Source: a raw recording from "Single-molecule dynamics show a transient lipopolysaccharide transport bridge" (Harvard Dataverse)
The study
The authors label one subunit of the machine (LptA, B, C, D or E), which carries LPS from the inner to the outer membrane, and film single molecules in bacteria (inferred to be live Escherichia coli) by TIRF, which lights only the cell side next to the coverslip.

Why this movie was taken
It is one of many recordings comparing labelled LptC, the inner-membrane-anchored subunit, with and without arabinose induction of LptC(G153R), a mutant with disrupted binding to LptA. This is an induced sample (arabinose concentration unknown). Yellow to white: labelled LptC (the file name says JF dye; tag and exact dye unknown). Blue: cell bodies from one phase-contrast still taken about 47 s earlier and repeated in every frame, so it cannot show change and may be offset. 150 frames, 0.10 s apart (0 to 15.2 s), the start of a 51 s recording; no stimulus during it. Crop 30.7 µm wide, 0.080 µm per pixel, smoothed, smooth background subtracted, fixed contrast (brightest objects saturate), no bleach or drift correction. Spots can vanish by bleaching, blinking or leaving the lit zone; some may be dye on the glass. Brightness and spot counts are not comparable between movies.

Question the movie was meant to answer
How do labelled LptC molecules move, or stay in place, in cells making LptC(G153R), compared with uninduced cells?

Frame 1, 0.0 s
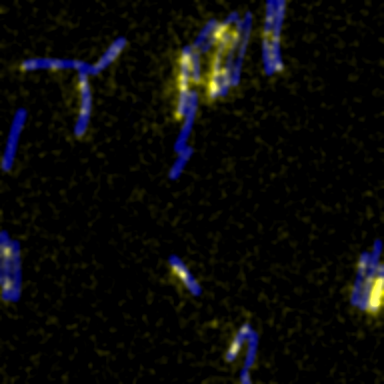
LptC sits in the inner membrane of these rod-shaped cells as one link in a machine that carries LPS to the cell surface. From other work, the ATP-driven LptB2FG complex extracts LPS and passes it to the periplasmic domain of LptC, which hands it to LptA. LptA bridges the periplasm to LptD/E in the outer membrane. LptC in a complete bridge should be held nearly still by the slow-moving outer-membrane translocon, while unbridged LptC should diffuse in the inner membrane. LptC(G153R) binds LptA poorly. If it competes with functional LptC for LptB2FG, it could change how many labelled molecules are bridged, and their motion should show that.

At the start, LptC signal differs greatly between cells. Members of the large cluster and one cell near its right-hand neighbours carry dense, overlapping signal, whereas several isolated or chained cells show almost none. The branched group has separable spots along its cells and near one pole, and the lone central cell has an elongated patch on one half. Uneven labelling, expression or illumination could explain this variation. The slight displacement of signal from some cell bodies may be overlay offset. One frame cannot separate bridged from diffusing LptC; persistence and displacement over the coming frames will be needed.

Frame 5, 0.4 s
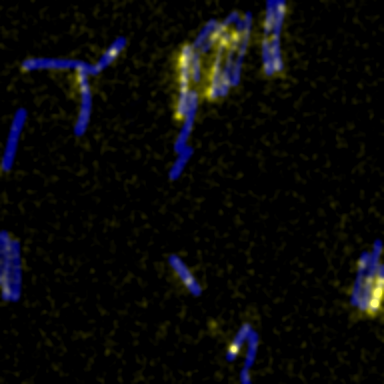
LptC now appears in two kinds of motion: some molecules roam the inner membrane while others hold still over these 0.4 s. In the lone central cell, the elongated patch loosens and fades, and a weaker spot ends up in the other half, nearly 1 µm away. That is compatible with unbridged LptC diffusing, although loss of one molecule and appearance of another would look similar.

By contrast, the LptC spot at the lower pole of the large cluster's left-hand cells persists throughout, as bridge-bound LptC would, though dye on the glass or slow polar molecules remain possible.

In one arm of the branched group, smeared LptC signal gives way to a compact spot by 0.3 s that stays put at 0.4 s. The streak in the hooked chain also narrows to a spot. Mobile LptC smears during an exposure, so these molecules may have slowed, perhaps by joining a bridge; equally, mobile neighbours may have bleached or left, exposing a slow one. Longer dwell times are needed.

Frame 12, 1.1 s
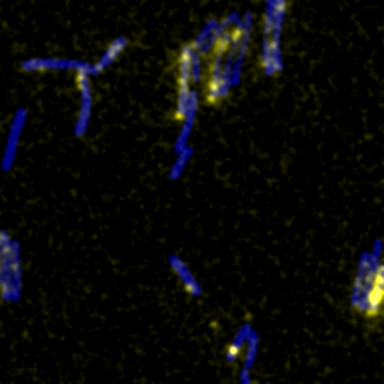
Individual LptC molecules now separate more clearly by how far they wander. The polar spot on the cluster's left-hand cells keeps its place to within about 0.1 µm through 1.1 s, as expected of LptC held in a bridge to the outer membrane. In the hooked chain, LptC is less firmly placed: it dims at 0.6–0.7 s, is bright again about 0.3 µm nearer the limb's tip by 0.9 s, and has started back by 1.1 s, as one loosely held molecule or two neighbouring ones would. A faint spot just outside this chain, with no cell under it, is stationary; it is probably dye on the glass, so immobility alone does not prove bridging.

The compact LptC spot in the branched group's arm blurs at 0.5 s but re-forms within about 0.1–0.2 µm at 0.6–0.7 s, so a pause of about 0.4 s remains plausible, before the signal there splits and spreads. In the lone cell, LptC in the lower half creeps some 0.6 µm nearer the pole between 0.5 and 0.8 s and then stays there, as a slowly diffusing inner-membrane molecule that has paused might. Dense cells remain too crowded to follow single molecules, and nothing here yet isolates an effect of G153R.

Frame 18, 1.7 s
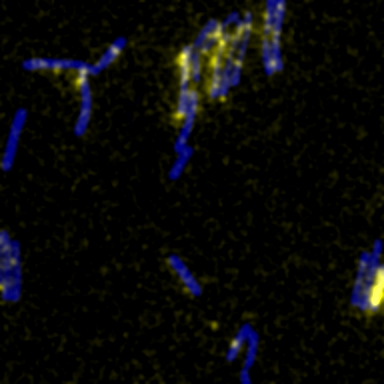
LptC in the hooked chain now moves steadily along its cell, so this molecule was not permanently held. From 1.1 s it creeps roughly 0.5 µm away from the limb's tip by 1.7 s, compact until about 1.3 s and then dimming and stretching along the cell axis. The probable dye on the glass just outside that chain does not shift, so stage drift is not the cause. LptC may have left a bridge and begun diffusing, though exchange with a second molecule in the same cell could look similar. Such release is expected when LptC–LptA contact is weak, but bridges may also turn over normally.

In the lone cell, LptC in the lower half keeps the place it reached earlier to within about 0.1 µm, while another molecule shows at the opposite pole at 1.4–1.5 s, so at least two are present. Both fade by 1.7 s, through bleaching, blinking or movement.

The polar LptC spot in the cluster persists, but dimmer and broader. Higher along those cells, another stays compact from 1.4 to 1.6 s, then spreads.

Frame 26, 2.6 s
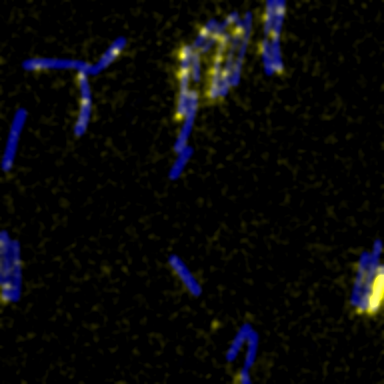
LptC now shows its clearest split between held and mobile molecules. In the cluster's left-hand cells, the polar LptC spot keeps its place and is compact again, so its dimming and broadening at 1.7 s was not release. A second spot at the upper end of these cells has persisted since the first frame, and another near the cluster's upper left holds from 2.0 to 2.6 s. Each fits LptC tethered through a bridge to the outer membrane, although crowding could hide exchange between molecules. A strong spot deeper in the cluster lasts only from about 1.8 to 2.3 s, perhaps a brief overlap or pause.

In the branched group's lower arm, LptC is distinct mid-cell at 2.1–2.3 s, then appears about 0.5 µm nearer the junction at 2.4 s and stays there to 2.6 s. Two short pauses separated by one quick displacement fit an unbridged molecule, or two molecules seen in turn; free inner-membrane diffusion is fast enough to cover that distance.

The hooked limb's LptC creeps further toward the bend and is then lost. The lone cell goes dark, probably by bleaching. Held molecules evidently remain despite induction, but G153R's effect needs the uninduced comparison.

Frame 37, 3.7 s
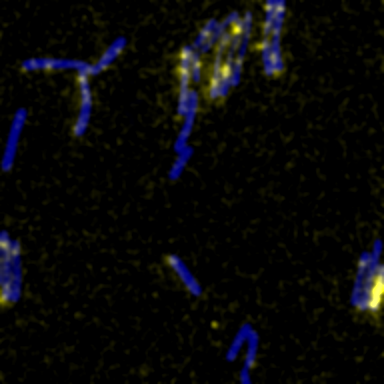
The longest-held LptC spot at the lower pole of the cluster's left-hand cells now disappears: it is still in place at 2.9 s and gone by 3.0 s. It shows no creep beforehand, scattering no more than the probable glass-bound dye, and no clear new spot appears beside it, so bleaching in place is more likely than release from a bridge, although a released molecule could be blurred by fast diffusion. Its roughly 2.9 s dwell is therefore only a minimum for the tether. LptC at the upper end of these cells remains there, weakening by 3.7 s, and another just below stays compact from 2.8 to 3.1 s before fading, so lifetimes vary.

In the branched group's left arm, LptC creeps about 0.9 µm toward the junction between 2.6 and 3.7 s in steps near 0.1 µm per frame. Its whole path corresponds to roughly 0.05 µm²/s, below published values for inner-membrane proteins of 0.13–0.4 µm²/s (PMC4276291), so it may be part of a larger or partly engaged complex.

LptC reappears at one pole of the lone cell at 3.7 s, so bleaching alone does not explain its darkness; a molecule may have blinked back or diffused into the lit zone. At the base of the hooked chain, nearly 3 µm from the limb that went dark, LptC brightens at 2.7 s, shifts about 0.4 µm and is gone by 3.1 s.

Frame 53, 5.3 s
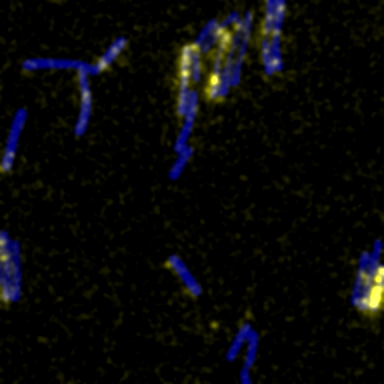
LptC is still held at a few sites in the large cluster while it comes and goes elsewhere. Deep in the cluster, one LptC spot stays within about 0.2–0.3 µm from 3.7 to 4.9 s and has faded by 5.0 s. This fits a bridge lasting at least 1.1 s, ended by bleaching or release, or a molecule confined near one place. LptC beside it is less steady, with its peak shifting several tenths of a micrometre before a much brighter focus forms from 5.1 s. In the left-hand cells, LptC brightens sharply at about 4.4 s, dims, and brightens again at about 5.0 s some 0.4 µm nearer the lower pole. Mobile molecules probably overlap a slow one, or a dye blinks, so brightening need not mean new bridges.

The lone cell has LptC at the upper pole and in its lower half at 4.5 s, is nearly dark at 4.8 s, then regains weak signal. The isolated cell left of the branched group, almost dark before, gains LptC at its lower pole by 4.8 s, so it does contain labelled LptC, probably entering the lit zone or leaving a dark dye state.

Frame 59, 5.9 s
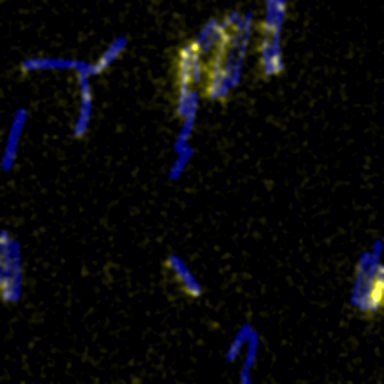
LptC in the large cluster is held at the tops of the left-hand cells while it loosens deeper in. There, the bright focus of 5.3 s keeps its place only until 5.5 s, about 0.4 s in all, then stretches along its cell and is a diffuse streak by 5.7 s. That favours mobile molecules crossing or pausing together over a new long-lived bridge, although bleaching of one molecule among moving neighbours would look similar. At the left-hand cells' upper ends, two LptC spots about 1.1 µm apart stay within roughly 0.1–0.2 µm. The one nearer the cluster's middle is new, clear from about 5.4 s; the other marks a site that has been occupied since the first frame. Both fit bridge tethering, or slow exchange at crowded poles, and exchange is the more likely for a site filled this long.

The probable glass-bound dye flickers without moving, so brightness alone cannot report binding or release.

In the lone cell, LptC builds at the lower pole, spreads along the cell at 5.8 s, and occupies both ends by 5.9 s. The isolated cell left of the branched group loses its polar LptC by 5.5 s, through release, bleaching or blinking.

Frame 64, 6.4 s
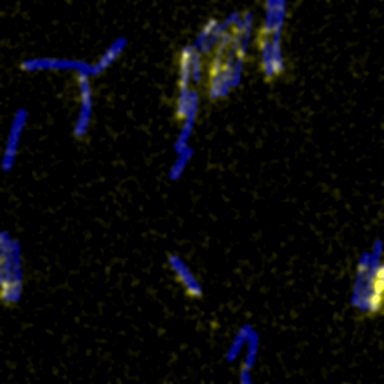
LptC's hold at the tops of the cluster's left-hand cells partly ends. Of the two spots there, the one nearer the cluster's middle is brightest at 5.9 s and lost as a distinct spot at 6.0 s, while its neighbour stays within roughly 0.1–0.2 µm through 6.4 s, though weaker. Loss in one step without creep suggests bleaching, but quick release into diffusing LptC would look the same. The neighbour still fits a bridge, or several slow molecules sharing a crowded pole.

At the lower pole of these cells, haze at 6.2 s gives way to a compact LptC spot at 6.3–6.4 s, near where the long-held molecule disappeared at 3.0 s. A roaming molecule was probably captured or slowed there, although a dye returning from a dark state remains possible; two frames cannot show tethering.

Deeper in, LptC peaks keep shifting among neighbouring sites, as overlapping mobile molecules would. In the lone cell, LptC fades from the upper end and remains at the lower pole, dimming and recovering.

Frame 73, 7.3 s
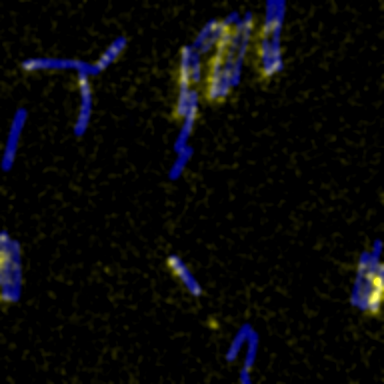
LptC in the large cluster holds at two sites, then loosens. At the lower pole of the left-hand cells, the spot I tentatively called a capture stays within about 0.3 µm from 6.3 to 7.1 s, brightest at 6.9 s, and is only haze by 7.3 s. That supports a pause of about 0.8 s, compatible with a short-lived bridge or slow polar LptC. Deeper in, a focus settles by 6.7 s, holds until 7.1 s, then gives way to a streak along the cell. Release into the inner membrane would explain this, though bleaching among mobile neighbours would too. The probable glass-bound dye stays compact at 7.3 s, so defocus is unlikely.

At these cells' upper end, the LptC site that had been filled since the first frame weakens from 6.5 s and is lost by about 6.8 s. A hold of over 6 s in so crowded a cell may be several molecules in turn.

The lone cell now has at least three separate LptC molecules: one at the upper pole, one about 1 µm farther in and one near the lower pole, all visible at 6.5–6.9 s. The first two brighten and hold while the lower one fades by 7.0 s and returns weakly, so its signal shifts between ends without any molecule crossing the cell.

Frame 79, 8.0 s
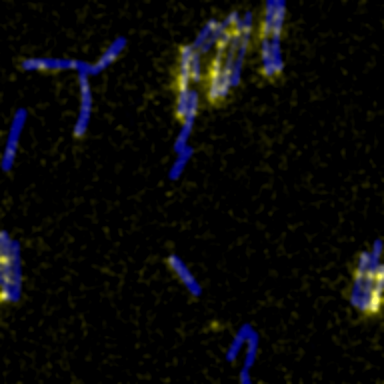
LptC is again holding at several sites for about half a second while molecules beside them keep moving. At the lower pole of the large cluster's left-hand cells, a compact LptC spot returns at 7.7 s and stays within about 0.2 µm through 8.0 s. A second LptC spot about 1 µm away, on the opposite side of this end, has been visible in most frames since 6.6 s, so the end holds at least two molecules. It probably slows or retains LptC, and those pauses need not all be bridges. In 2D projection, diffusion around the curved cap could also look slow.

Partway up these cells, LptC keeps one site from about 7.4 to 7.8 s, then brightens and spreads along the cell by 8.0 s, as if mobile molecules joined it or it loosened. Deeper in, a focus at 7.4 s becomes a streak, then re-forms at 7.9 s and peaks about 0.7 µm lower at 8.0 s, suggesting overlapping mobile LptC.

LptC at the lower pole of the cluster's right-hand neighbour holds from 7.4 to about 7.9 s, then spreads. In the lone cell, the upper-pole and inner molecules stay about 1 µm apart until 7.8 s. The inner one is lost by 7.9 s, by bleaching or departure, while the polar one only dims.

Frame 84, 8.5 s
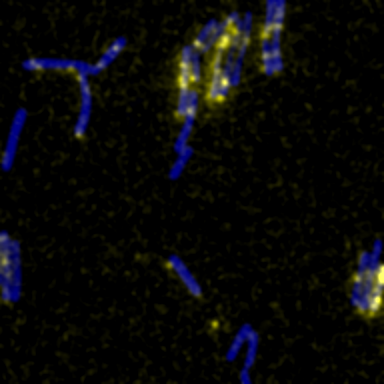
LptC in the large cluster again holds at separate sites whose stays end at different times. Partway up the left-hand cells, the streak of 8.0 s condenses into a focus that stays within about 0.1–0.2 µm from 8.1 to 8.3 s, then spreads along the cell. That brief concentration fits mobile molecules pausing or overlapping better than a lasting bridge.

At these cells' lower pole, LptC keeps its place since 7.7 s but is faint by 8.5 s, so it is bleaching, blinking or leaving. The second spot at the same end, already there on the opposite side, brightens by 8.3 s and shifts about 0.3 µm inward, so the two are different molecules.

Deeper in, one LptC focus weakens and broadens after 8.2 s, while another about 1 µm away stays within 0.2 µm from 8.1 to 8.5 s, as a tethered molecule would.

In the lone cell, LptC is clear again at the upper pole by 8.2 s, in the same place, so its dimming was not loss. Both poles are occupied at 8.3 s by different molecules.

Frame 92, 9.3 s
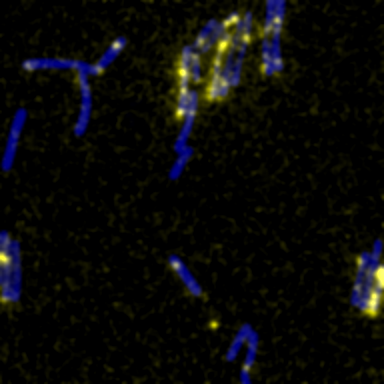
LptC gives a clear single-cell example of slowing in the branched group: in the lower arm, where molecules are sparse, it starts at the tip at 8.5 s, moves about 0.5 µm inward by 8.8 s, then keeps its place to roughly 0.1–0.2 µm until 9.1 s and is gone by 9.2 s. Brief capture by a bridge or slow diffusion near the pole would fit, ended by release or bleaching.

In the large cluster's left-hand cells, LptC at the lower pole is clear again by 8.8 s within 0.2 µm of where it faded, and brightens to 9.3 s. The fading therefore need not have been bleaching or release; a dye could have blinked, or another molecule arrived. Its neighbour about 1 µm away also stays but weakens. Partway up, shifting streaks give way to a compact focus from about 9.1 s, too brief so far to call tethering.

Deeper in, the LptC focus I called possibly tethered drops out at 8.6 s and returns about 0.3 µm lower from 8.7 to 9.0 s, so it was loosely confined for about 0.9 s or was replaced. In the lone cell, LptC at the upper pole dims at 9.0 s and recovers about 0.3 µm nearer mid-cell by 9.2 s, the first sign that this molecule is moving.

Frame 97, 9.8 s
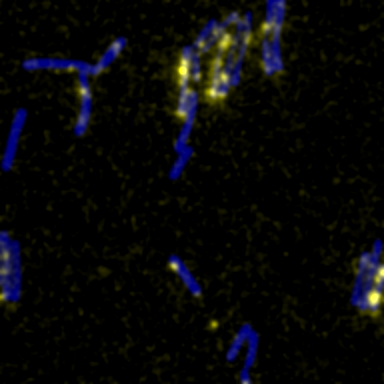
LptC partway up the large cluster's left-hand cells now shows a convincing hold: the focus that formed at about 9.1 s stays within about 0.2 µm through 9.8 s, brightest at the end. I called it too brief for tethering, but at 0.6–0.7 s it now fits an LptA-linked bridge, although mobile neighbours passing through probably add to its brightness. At these cells' lower pole, LptC also keeps its place to about 0.2 µm throughout, dimming slightly at 9.8 s, while its neighbour on the opposite side shifts, brightens at 9.5–9.6 s and is then lost. The two spots at one end therefore end their stays independently, as separate molecules would.

The branched group shows sparse molecules changing state. LptC at the left arm's tip is lost after 9.5 s, and the upper arm's LptC dims after 9.6 s. Meanwhile LptC in the lower arm becomes distinct at 9.6 s and stays put to 9.8 s, perhaps a capture, though a dye leaving a dark state would look the same.

The lone cell keeps LptC near its upper pole, now about 0.4 µm farther in than at 8.8 s, and the lower pole is occupied again at 9.6–9.7 s.

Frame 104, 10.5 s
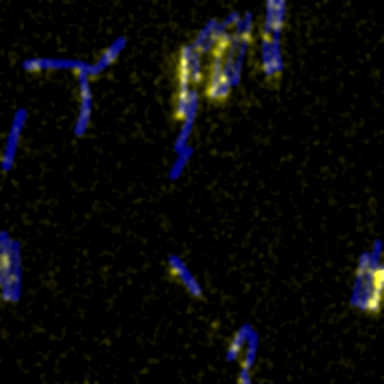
LptC partway up the large cluster's left-hand cells is held for about 1 s before that hold is lost. Its focus, in place since about 9.1 s, begins to dim but remains within about 0.1–0.2 µm at 10.2 s. A second LptC spot roughly 0.8 µm nearer the lower pole is already visible then, so it is a different molecule and not the first one released. By 10.5 s LptC is beaded along the cell, as mobile molecules overlapping slow ones would look. The lower pole stays occupied throughout, faintest at 9.9 s and clear again from 10.1 s, always within about 0.2 µm, so one slow molecule with a fluctuating dye is the simplest reading.

Deeper in, LptC at a lower pole stays within 0.2–0.3 µm until 10.4 s, then dims, through bleaching or release.

In the branched group, the possible capture in the lower arm weakens by 10.3 s after about 0.7 s, while LptC reappears some 0.7 µm in from the left arm's tip. The hooked chain's short limb gains LptC by 10.2 s; from 10.3 to 10.5 s its main spot stays within about 0.2 µm, with weaker signal beside it, so this molecule has slowed at least briefly.

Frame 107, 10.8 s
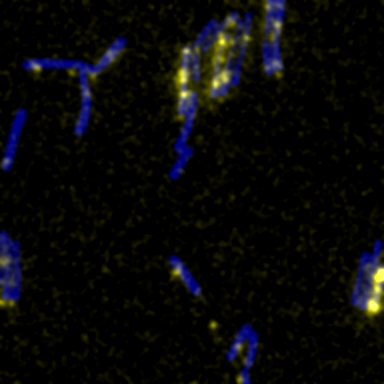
LptC in the large cluster's left-hand cells shows both quick movement and renewed slow sites. Signal in the upper half shifts about 1 µm to the cells' upper end between 10.5 and 10.8 s, as an unbridged molecule could, though two molecules seen in turn would look alike. Partway up, LptC condenses into a focus that stays within about 0.2 µm from 10.6 to 10.8 s, at a site filled since 10.2 s. About 1.4 µm nearer the lower pole, another spot is equally steady from 10.5 s. Both could be LptC tethered through LptA, but these times are short, and mobile neighbours probably contribute to the brighter focus. At the lower pole, LptC fades in place by 10.8 s after a stay of about 2 s since 8.8 s, by bleaching, blinking or release.

Deeper in, LptC leaves the pole by 10.6 s as a streak and is concentrated roughly 0.7 µm up the cell at 10.7–10.8 s, compatible with redistribution of mobile molecules.

In the lone cell, LptC keeps creeping from the upper pole toward mid-cell, about 0.5 µm farther along than at 9.8 s, while a lower-pole signal comes and weakens. In the branched group's left arm, LptC stays about 1 µm in from the tip.

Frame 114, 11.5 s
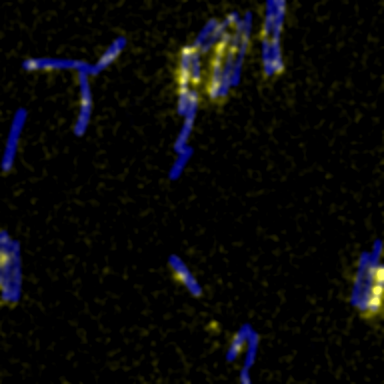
LptC in the large cluster's left-hand cells keeps two of its slow sites and gains others. The upper of the two spots I described as steady stays within about 0.2 µm to 11.5 s, now filled for about 1.3 s, although its brightness fluctuates. That fits a bridge, or molecules replacing one another at one place. The lower spot creeps about 0.4 µm toward it by 11.5 s, so that molecule is not firmly held, and another appears across the cell from 11.1 s. LptC at the cells' upper end has stayed within about 0.2 µm since 10.8 s. On the adjacent side, LptC appears by 11.2 s and keeps its place to 11.5 s, still too brief to call a bridge.

Deeper in, LptC near the lower pole spreads at 10.9 s, focuses at 11.3 s and is a streak again by 11.5 s, as a mobile pool would.

In the lone cell, LptC is at the lower pole from 11.2 to 11.4 s, then nearly lost. The other molecule has now crept about 1 µm from the upper region to near mid-cell since 9.0 s, in steps near 0.1 µm per frame. Its gradual path argues for one slow, unbridged or partly engaged molecule rather than exchange.

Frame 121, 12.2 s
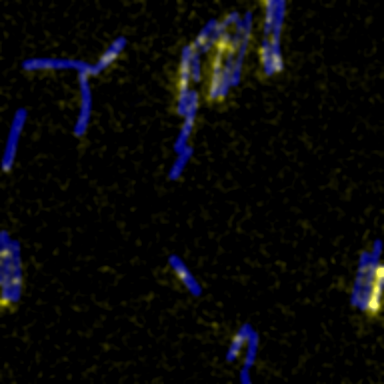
LptC in the large cluster's left-hand cells loses several of its slow sites over this interval, while others keep their hold. The possible capture on these cells' adjacent side is gone by about 11.7 s. LptC at their upper end dims and recovers in place, then is lost by 12.1 s after a stay of about 1.2 s. Partway up, the long-filled site is bright at 11.8 s and much weaker at 12.1–12.2 s, but its remaining signal has not moved. Release, bleaching or blinking could each contribute. The probable glass-bound dye also dims in place after 11.6 s, a reminder that loss of light need not mean unbinding, and compact LptC at the right-hand edge argues against general defocus.

Deeper in, LptC at the lower pole concentrates at 11.7–11.8 s and then spreads, whereas LptC nearer the upper end stays within about 0.2 µm throughout, as a bridged molecule might.

In the lone cell, LptC now keeps its near-mid-cell position to within about 0.3 µm, so after its earlier creep it has probably slowed or been captured. The branched group's lower arm loses its LptC by 12.2 s.

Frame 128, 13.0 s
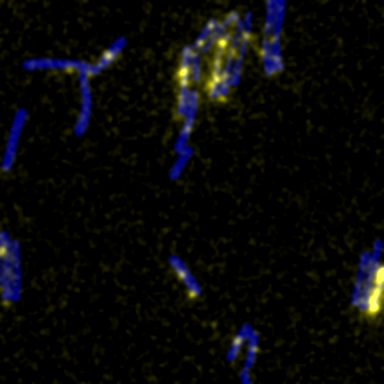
LptC is held for longest where earlier sites lasted. Near the upper end deep in the large cluster it keeps the same position to about 0.2 µm, although it stretches along the cell at 12.6 s and is compact again by 12.8 s. Partway up the left-hand cells, the site that weakened at 12.2 s brightens again in place by 12.8 s. Both fit bridged molecules with mobile neighbours passing through, or molecules replacing one another at a slow site. A second focus about 0.7 µm nearer the upper end brightens sharply at 13.0 s, and LptC near the deep lower pole keeps shifting its peak.

In the thin, sparsely labelled cell below the left-hand cells, LptC creeps roughly 0.4 µm away from them by 12.6 s, then stays within about 0.2 µm to 13.0 s, perhaps slowing on capture. In the hooked chain's short limb, LptC nearer the bend stays visible throughout, shifting only about 0.3 µm toward the tip.

In the lone cell, LptC near mid-cell has now stayed for about 1.5 s, strengthening the case for capture, while other LptC becomes clear at the lower pole by 12.9 s. The probable glass-bound dye stays faintly visible at its fixed place, so its dimming was not complete bleaching.

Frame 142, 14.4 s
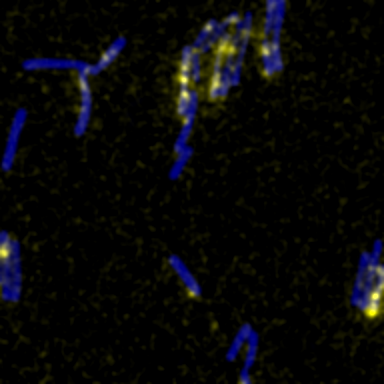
LptC now ends several of its clearer holds. In the hooked chain's long limb, where molecules are sparse, LptC stays within about 0.15 µm from 13.2 to 13.9 s, then shifts about 0.4 µm along the cell while fading and is gone by 14.4 s. The movement before loss suits release from a bridge lasting at least 0.7 s better than bleaching in place. In the lone cell, near-mid-cell LptC lasts until about 13.9 s, a stay of about 2.4 s after its creep from the upper pole, while the lower pole remains occupied afterwards.

Deep in the large cluster, both slow sites persist to 14.2 s, then spread, so mobile molecules probably now dominate there. In the left-hand cells, the focus that brightened at 13.0 s moves about 0.6 µm toward the upper end by 13.4 s, while LptC partway up remains within about 0.3 µm of a site filled since 10.2 s, fading for only about 0.1 s at 13.9 s, so defocus is unlikely.

In the thin cell below, LptC drifts back about 0.6 µm toward those cells between 13.9 and 14.4 s, which weakens my suggestion of capture. Dense LptC in the right-edge cells thins to a polar concentration, with a second focus above it, through bleaching or redistribution.

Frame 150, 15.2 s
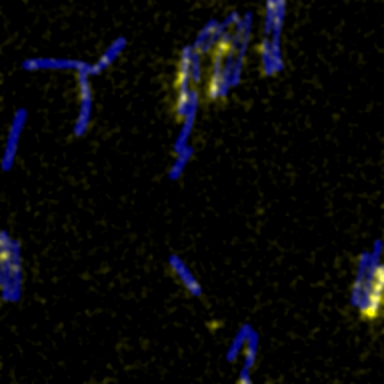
LptC in the right-edge cells separates into one held site and a mobile pool. The polar concentration stays within about 0.2 µm throughout, while a second focus roughly 1.3 µm up the cell lasts only until 14.8 s, then merges into signal that extends along the cell to 15.2 s. This recovery means bleaching alone does not explain the earlier thinning; redistribution or blinking must contribute. Several bridged or slow polar molecules could keep the pole bright.

In the large cluster's left-hand cells, LptC partway up dims at 14.5 s, regains its place and holds through 15.0 s, then stretches and weakens by 15.2 s. That site has been filled almost continuously since 10.2 s, long enough that replacement of molecules at a slow place is as likely as one bridge. Another spot about 1.2 µm nearer the lower pole is nearly as steady. Deeper in, LptC focuses near the lower pole by 14.7 s and shifts about 0.5 µm poleward, while the upper slow site becomes distinct again, so mobile molecules did not displace it for long.

The lone cell's lower LptC is not lost but creeps about 0.7 µm away from the pole between 14.1 and 15.2 s, dimming as it goes, as an unheld molecule would. Held and mobile LptC therefore coexist to the end; attributing either to G153R requires uninduced cells.

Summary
LptC sits in the inner membrane and passes LPS from LptB2FG to LptA, which bridges to LptD/E in the outer membrane. From other work, bridged LptC should be nearly immobile and unbridged LptC should diffuse. In these induced cells both behaviours coexisted from 0 to 15.2 s. LptC at the lower pole of the large cluster's left-hand cells was as still as the probable glass-bound dye until 2.9 s, and the same pole was filled again at 6.3–7.1 and 7.7–10.7 s. Crowded sites stayed filled longer, probably by more than one molecule: the left-hand cells' upper end (0–6.7 s), partway up them (10.2–15.0 s, with one brief gap) and deep in the cluster (about 8.3–14.2 s). Other LptC crept along the hooked chain (1.1–1.7 s), along the branched group's left arm (2.6–3.7 s) and from the lone cell's upper pole to mid-cell (9.0–11.5 s). The paths of these creeping molecules correspond to only about 0.05–0.08 µm²/s, below published values of 0.13–0.4 µm²/s for inner-membrane proteins (PMC4276291), although 0.1 s exposures favour finding slow molecules. Stays ended by release, bleaching or blinking.

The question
This movie answers the question partly. In induced cells, some LptC stays within about 0.1–0.3 µm for up to nearly 3 s in clearly separate spots, while other LptC creeps, pauses or spreads (held: 0–2.9, 8.8–10.7, 11.5–13.9 s; mobile: 1.1–1.7, 5.5–5.7, 9.0–11.5 s). Induction therefore probably has not abolished slow, possibly bridged LptC. The movie cannot show whether LptC(G153R) reduces the held fraction or shortens stays, because crowding hides molecular identity and bleaching cuts stays short. Uninduced recordings of the same dataset also contain both held and mobile spots; spots staying within 0.2 µm for at least 1 s made up 13% of detections in two of them, against 9% here and 13% in another induced recording. Those figures include stuck dye and depend on labelling and crowding, so they reveal no effect either way. Probable glass-bound dye, in place to the end, shows that immobility alone does not prove bridging. Tracking across many matched recordings is needed.

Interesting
1. LptC returns to, or stays at, the same places, especially the left-hand cells' lower pole (0–2.9, 6.3–7.1, 7.7–10.7 s). Inner-membrane proteins linked to clustered outer-membrane proteins take on their restricted movement (shown for TolA and a colicin, PMC5852019), so clustered translocons could recapture LptC, but polar curvature or dye blinking could look similar. Confidence is moderate for recurrence and low for the cause. Two-colour imaging with LptD, plus mapping stays in cells with little labelled LptC, would test this.

2. LptC signal differs strongly between neighbouring cells: one right-edge cell stays bright throughout, while the isolated cell left of the branched group is nearly empty. Dye entry, expression or TIRF contact could differ, and uneven induction could add variable competition. I am confident of the difference, not its source. A co-expressed reporter for LptC(G153R) and a bulk dye-uptake control would separate these.

3. A single LptC molecule may switch state within seconds. In the sparsely labelled lone cell, one spot stays confined near the upper pole (6.5–8.9 s), creeps about 1 µm toward mid-cell (9.0–11.5 s) and is confined again (11.5–13.9 s). This could be bridge loss and recapture, or movement of a larger complex; confidence is moderate that it is one molecule and low for the cause. Sparser labelling, longer-lived dye and varied illumination intervals would distinguish unbinding from bleaching.

